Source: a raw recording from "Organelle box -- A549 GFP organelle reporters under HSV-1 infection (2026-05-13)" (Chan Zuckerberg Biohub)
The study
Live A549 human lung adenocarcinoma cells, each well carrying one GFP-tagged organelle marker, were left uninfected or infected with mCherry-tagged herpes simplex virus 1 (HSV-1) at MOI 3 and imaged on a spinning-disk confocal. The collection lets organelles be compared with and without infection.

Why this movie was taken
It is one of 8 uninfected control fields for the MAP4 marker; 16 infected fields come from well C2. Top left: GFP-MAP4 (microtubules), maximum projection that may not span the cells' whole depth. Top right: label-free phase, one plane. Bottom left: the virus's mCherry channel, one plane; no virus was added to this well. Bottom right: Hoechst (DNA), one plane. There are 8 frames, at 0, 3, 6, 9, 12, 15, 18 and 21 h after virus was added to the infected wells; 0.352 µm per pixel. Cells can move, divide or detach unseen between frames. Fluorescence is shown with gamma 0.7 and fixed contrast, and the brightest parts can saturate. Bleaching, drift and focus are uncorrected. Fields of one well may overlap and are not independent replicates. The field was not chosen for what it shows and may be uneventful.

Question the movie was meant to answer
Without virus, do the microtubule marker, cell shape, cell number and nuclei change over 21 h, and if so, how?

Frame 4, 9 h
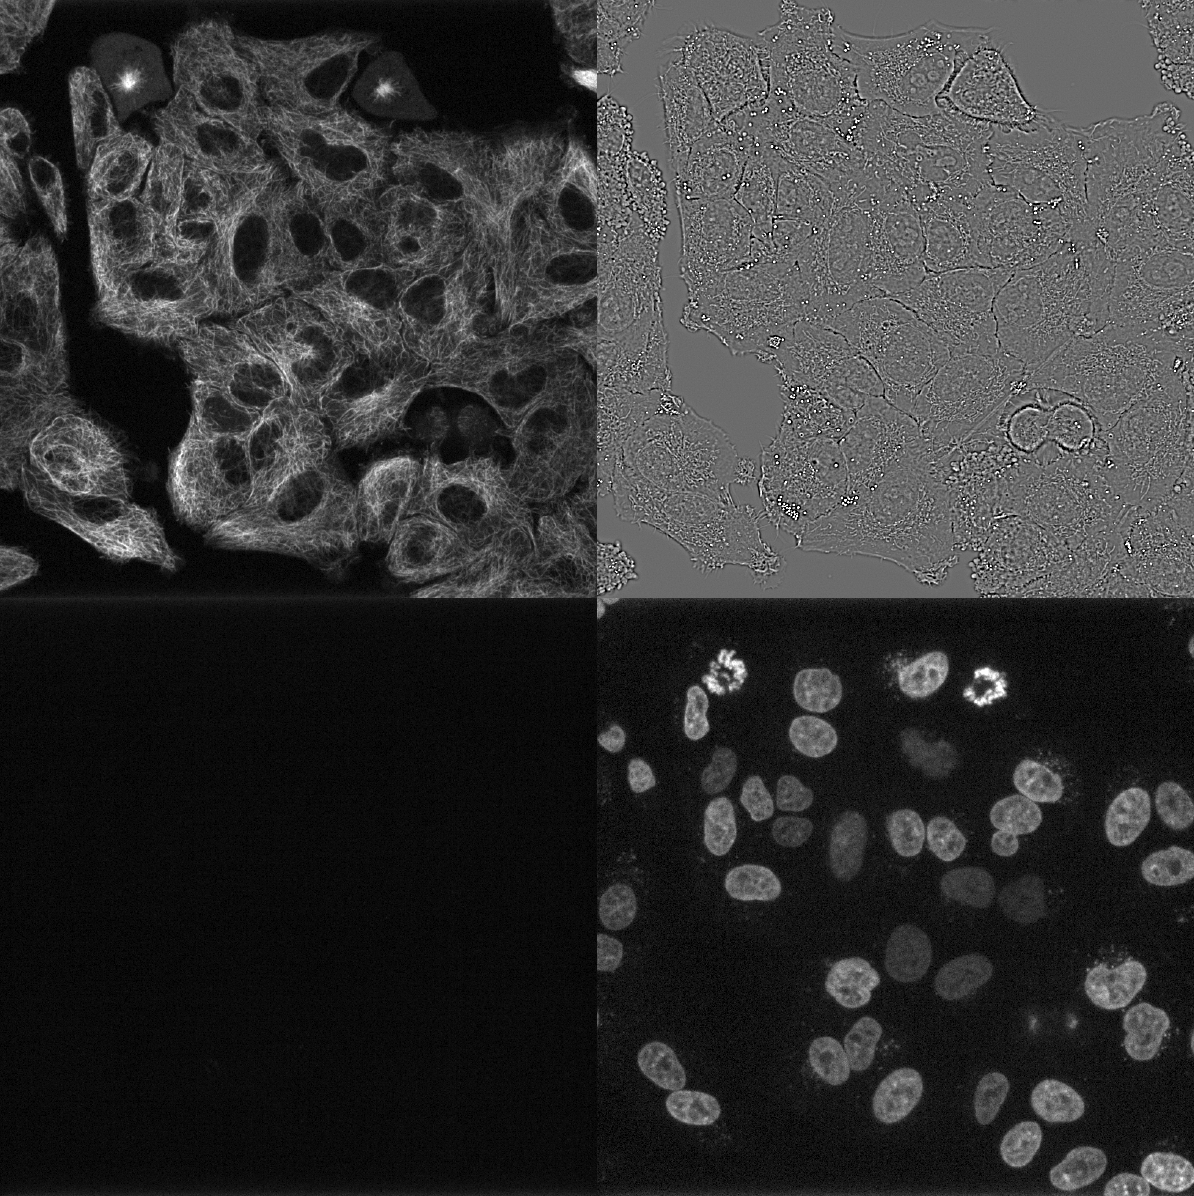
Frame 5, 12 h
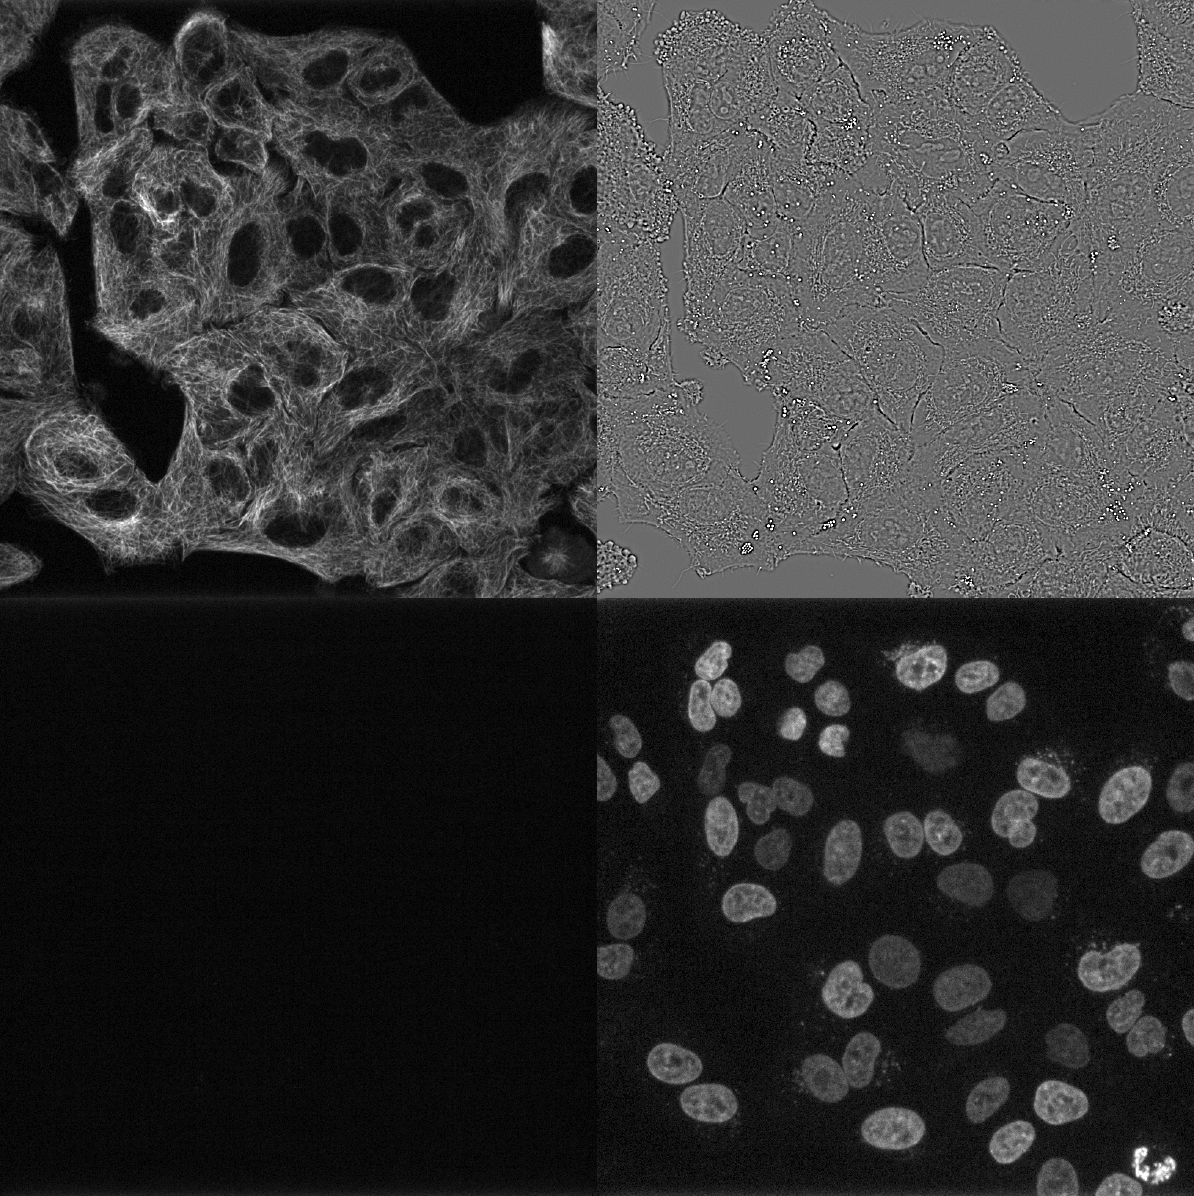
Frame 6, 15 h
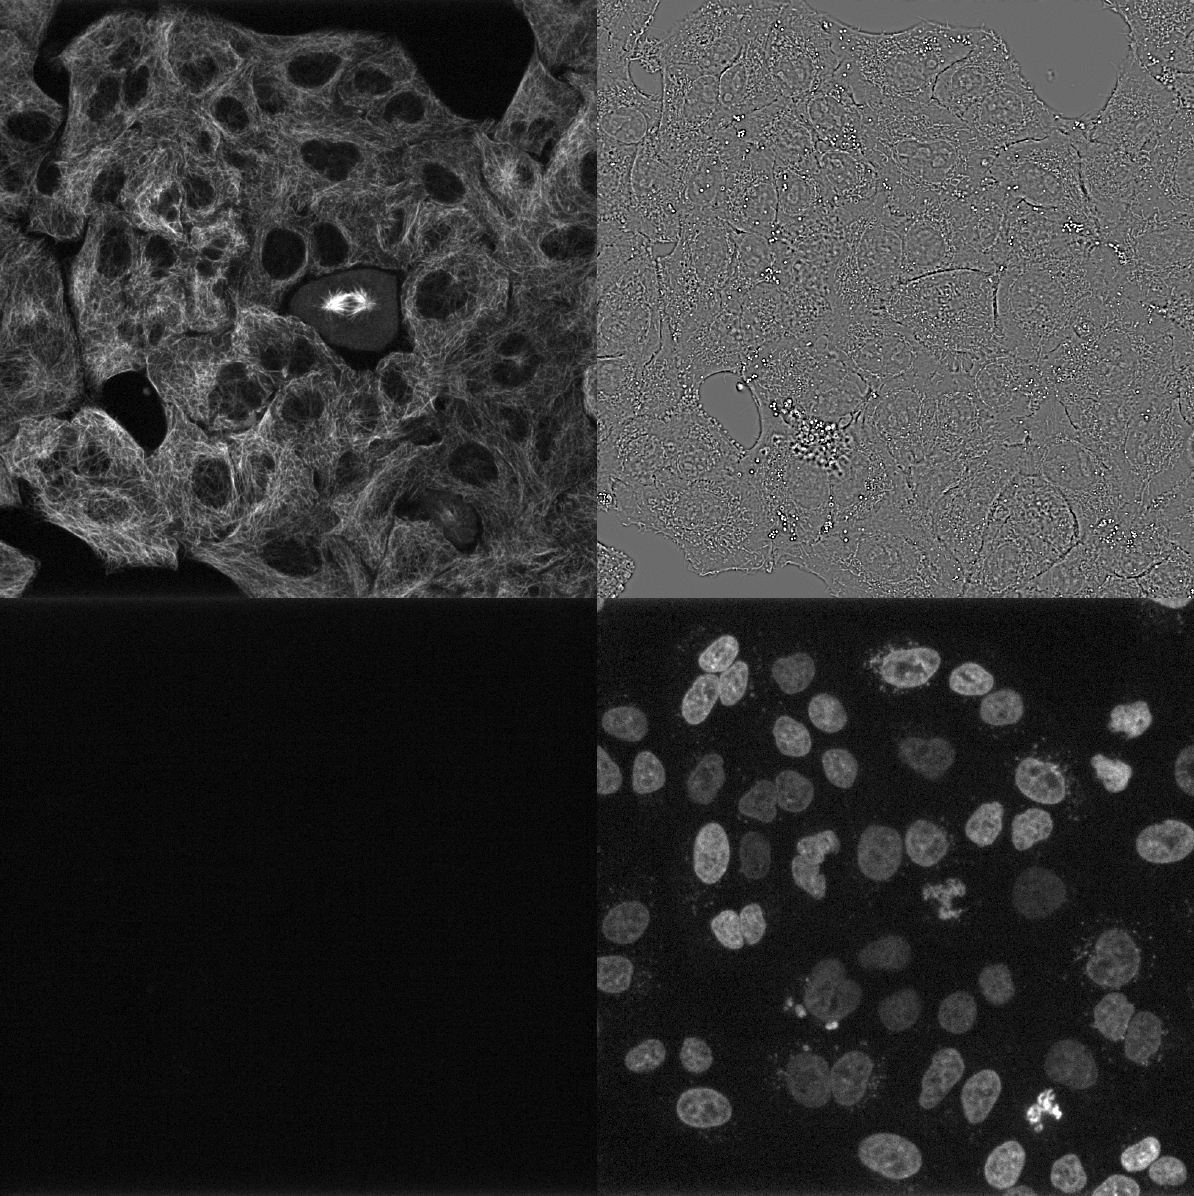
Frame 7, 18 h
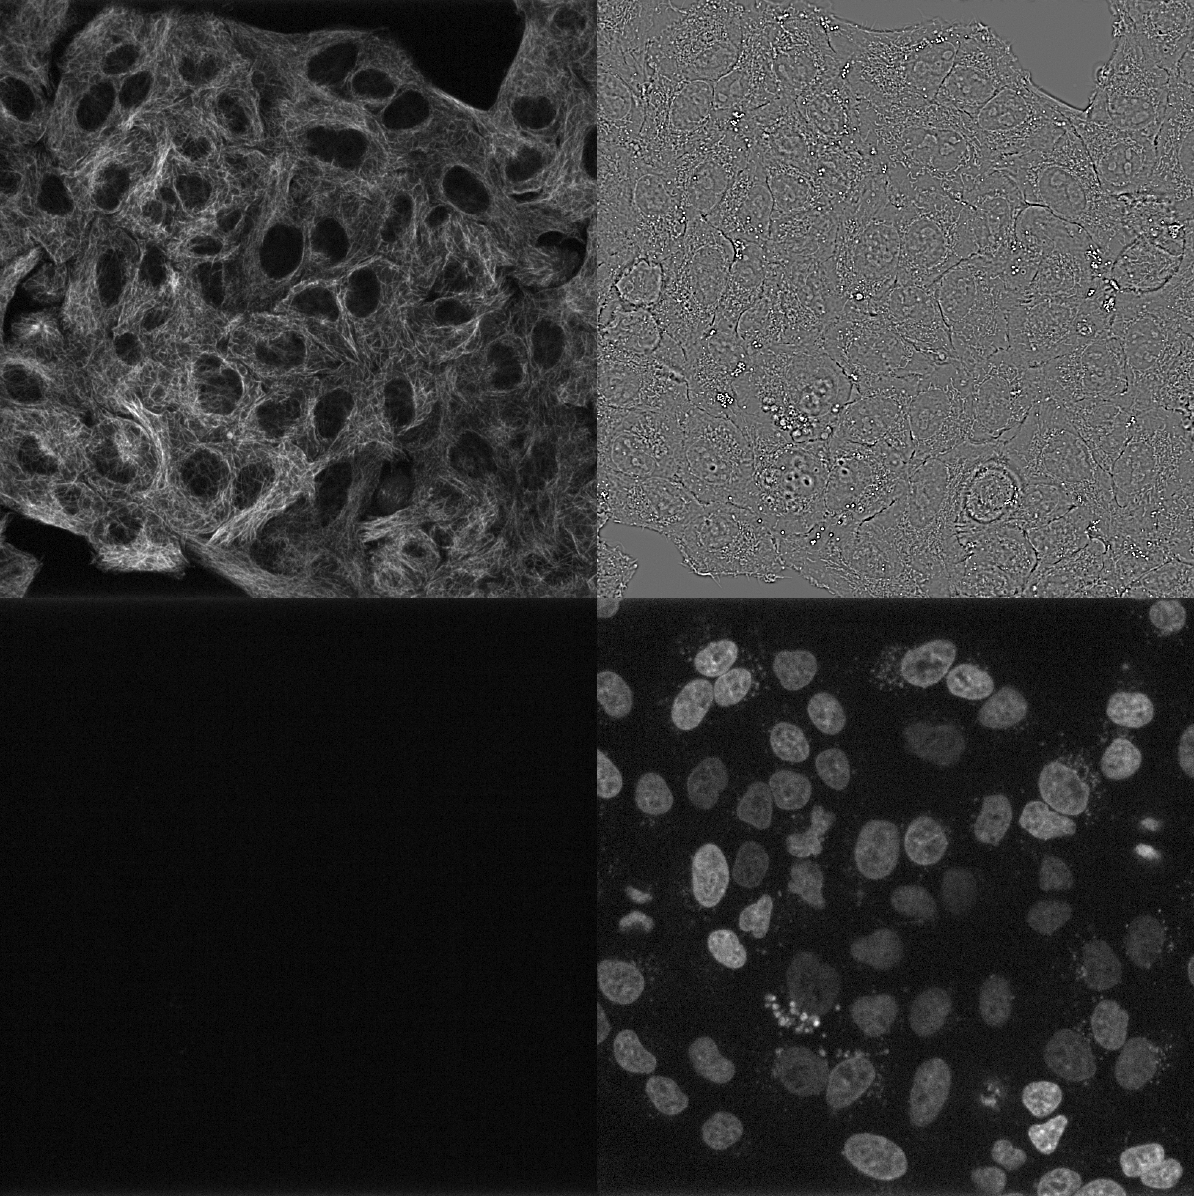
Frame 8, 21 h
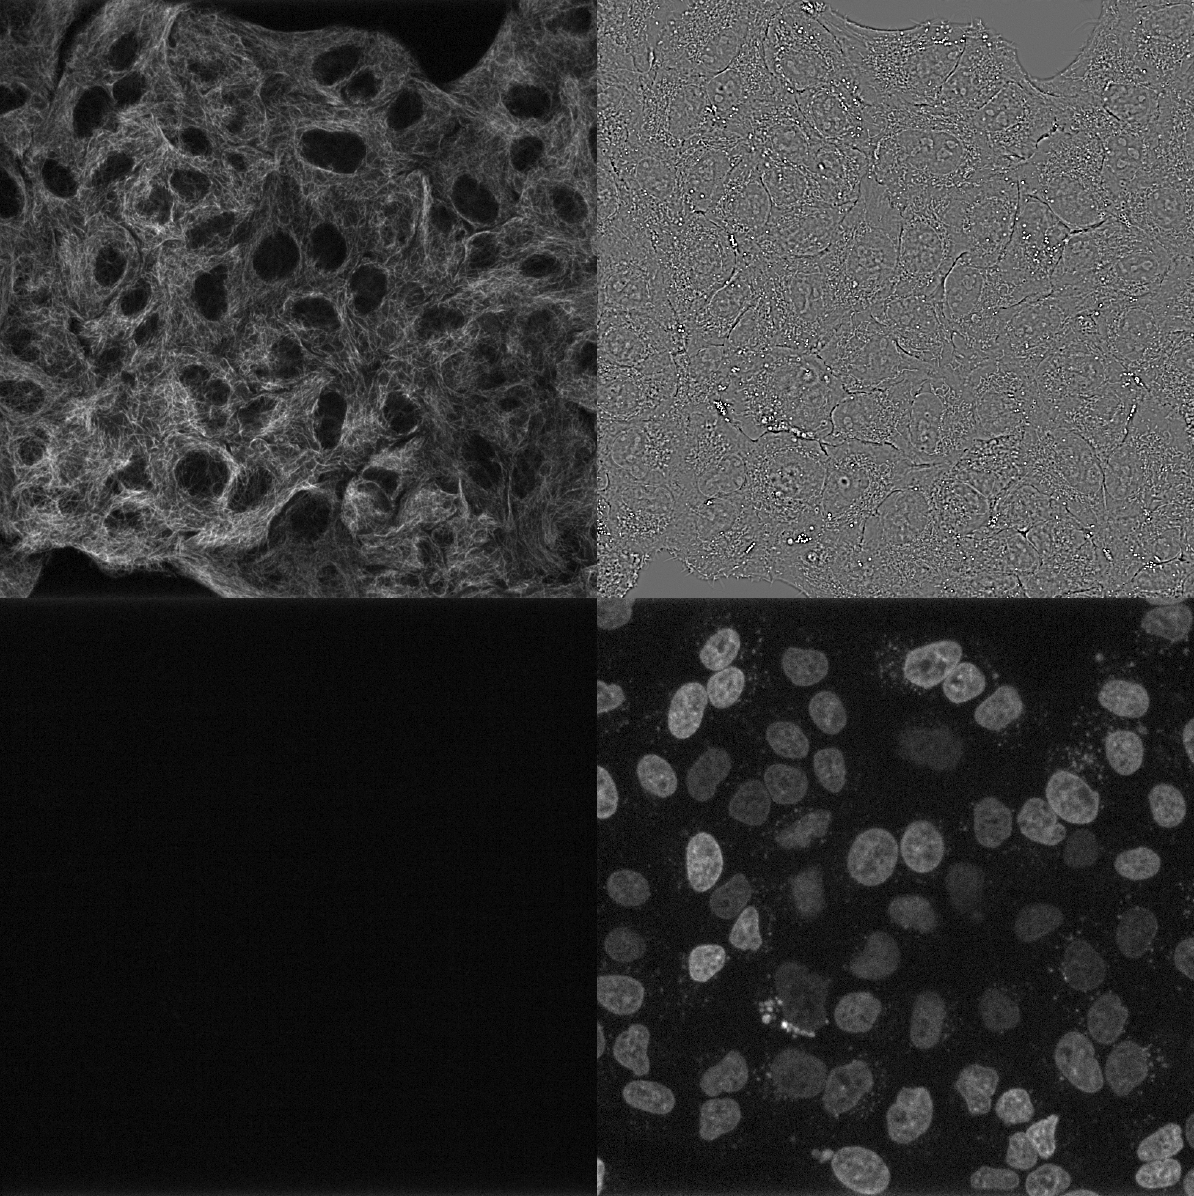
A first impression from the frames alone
Bright DNA fragments appear beside a persisting nucleus that loses Hoechst signal, then cluster. Seen: at 15 h a refractile cluster with small bright DNA fragments appears next to a notched nucleus that has lost about half its in-plane Hoechst signal since 12 h. Fragments are more numerous among vacuoles at 18 h and tightly grouped beside a very dim nucleus at 21 h, while MAP4 filaments still fill that cell. Inference: a dying neighbour may have been engulfed, or the persisting nucleus may have shed DNA and survived. Epithelial engulfment of apoptotic cells is known; a live nucleus losing this much DNA would be much more unusual. The coincidence in time and place is why it deserves checking.

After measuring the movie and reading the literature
Dead-cell debris probably lands beside a dimming nucleus
In one place in an uninfected culture, a lump of vacuoles with bright DNA-dye specks appears beside a persisting nucleus that loses most of its dye signal in the imaged plane; the simplest reading, not proven, is debris from another dead cell plus a separate dye or focus change, rather than a nucleus shedding its DNA.

What decides between the readings cannot be tested here: there is no Hoechst z-stack, membrane or death marker, and frames are 3 h apart. No dying source cell was seen in the main field (0 of 1 event).

The observation is real. A notched nucleus beside a closing gap persists from 12 to 21 h while bright Hoechst-positive specks appear next to it. Its in-plane signal falls 62% between 12 and 15 h and about 75% by 21 h, the steepest of 255 transitions here and of 687 in three sister fields, though only about three robust deviations beyond its contemporaries, and it had been fading since 0 h. Specks number about 4, 11 and 8 at 15, 18 and 21 h.

Is the dimming nucleus the source? Probably not, by inference. The refractile mass overlaps the target and two nuclei below it, as debris on or between cells would. In sister field D2_4 a rounded body with condensed, saturated Hoechst is seen at 0 h, and a similar mass with bright specks lies 33 µm away between cells at 3 h. Thus at 1 of 2 speck sites a dead-looking cell precedes the specks, although its identity across 3 h is inferred. Dimming also occurs away from specks: another persisting nucleus in the main movie halved at 12-15 h, and one in D2_4 fell to 0.57.

The evidence against this separation must be stated. The nucleus beside the D2_4 specks fell to 0.66 in one interval while its neighbour stayed at 0.97, which corrects my first draft. Debris may therefore dim adjacent nuclei, for example by displacing them from the plane; two sites cannot show it. The in-plane fragment signal is also of the order of the nuclear loss, so shedding is not excluded.

How the data were made matters. Hoechst and phase are single planes, so a shift or flattening of this one nucleus could produce much of the dimming, and a corpse could enter the plane suddenly. MAP4 is a maximum projection, so intact filaments may partly belong to overlying cells. Gamma and saturation make the integrals approximate. A field-wide focus or bleaching step is excluded. Faint extranuclear puncta rose in 4 of 4 uninfected fields, so Hoechst outside nuclei is not by itself DNA.

Engulfment of dead cells by non-professional cells is established (PMC6695441, PMC6796833, PMC7448217); engulfment here is untested. Hoechst efflux varies with cell type (PMC6123973). The record has no paper and mentions none of this. This is one event in one well, most likely ordinary debris.

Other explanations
1. The nucleus shed its own DNA and the cell survived: about 8%. For: coincidence; steepest drop of 942 uninfected transitions; the in-plane fragment signal (108k-235k) is of the order of the nuclear loss (about 340k-405k). Against: the nucleus keeps its outline and does not shrink; it was already fading; the mass overlaps several cells; halving also occurs without specks. A single plane cannot balance the account.
2. Dye moved from nucleus to lysosomes or vacuoles in one living cell: about 15%. For: faint extranuclear puncta rise in 4 of 4 uninfected fields (20 to 184, 8 to 104, 12 to 171, 10 to 206 from 0 to 21 h). Against: these specks reach cluster peaks of 445-523 against mostly 60-200 for ordinary puncta, and nuclear signal and puncta correlate weakly positively (rho 0.15-0.34), not negatively.
3. Displacement or flattening under or over the mass as the cause of dimming: compatible with the main explanation. The 0.66 fall beside the D2_4 specks and the dip in relative edge sharpness at 15 h (0.216 to 0.139) fit; recovery of sharpness to 0.193 with signal still low does not fit focus alone.
4. A different nucleus replaced the target: about 5%; the matching notch argues against it.
5. Display artefact or noise: under 2%.

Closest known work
Nearest opened: PMC6695441 (passages read): 21 normal tissue cell lines engulf dead cells. Same: non-professional cells with dead cells. Differs: counts of whole round corpses with a crescent host nucleus, no time course of DNA specks. Left as new: only this one incidental A549 example, with engulfment itself unproven.
PMC6796833 (passages read): live NIH3T3 peers engulf apoptotic, necroptotic and pyroptotic cells; death there is induced.
PMC7448217 (passages read): airway epithelial cells engulf apoptotic cells; a VEGF test.
PMC6123973 (passages read): live cells efflux Hoechst to varying degrees by cell type; in its H322 cells efflux appeared insignificant. It makes dye loss possible here but does not show it for A549.
PMC12350110 (abstract only): viable macrophages extrude nuclear DNA into cytoplasm and vesicles; closest to the unusual reading, but macrophages with a defined trigger.
PMC11882782 (abstract only): cytoplasmic chromatin fragments in senescent cells.

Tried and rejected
Withdrawn: my first draft said the nucleus beside the D2_4 debris held steady at 128, 125, 122. A check had merged nuclei and missed the earlier frames; discs on single nuclei show 349, 231, 214, 214 at 6-15 h.
Global focus or bleaching step at 15 h: rejected.
Nuclear dye moving to lysosomes as a general rule: a negative correlation was expected, a weak positive one was found.
Spot counts in a check included nuclear texture and were replaced by extranuclear counts. First fragment integrals included the nuclear edge and were replaced.
The automatic search for MAP4 holes without Hoechst missed the pocket visible at (225,415), so its negatives do not count. The automatic speck detector missed most of the D2_4 debris, so 1 of 3 is a minimum.
Several low-ratio hits in sister fields were mitoses or mismatches.

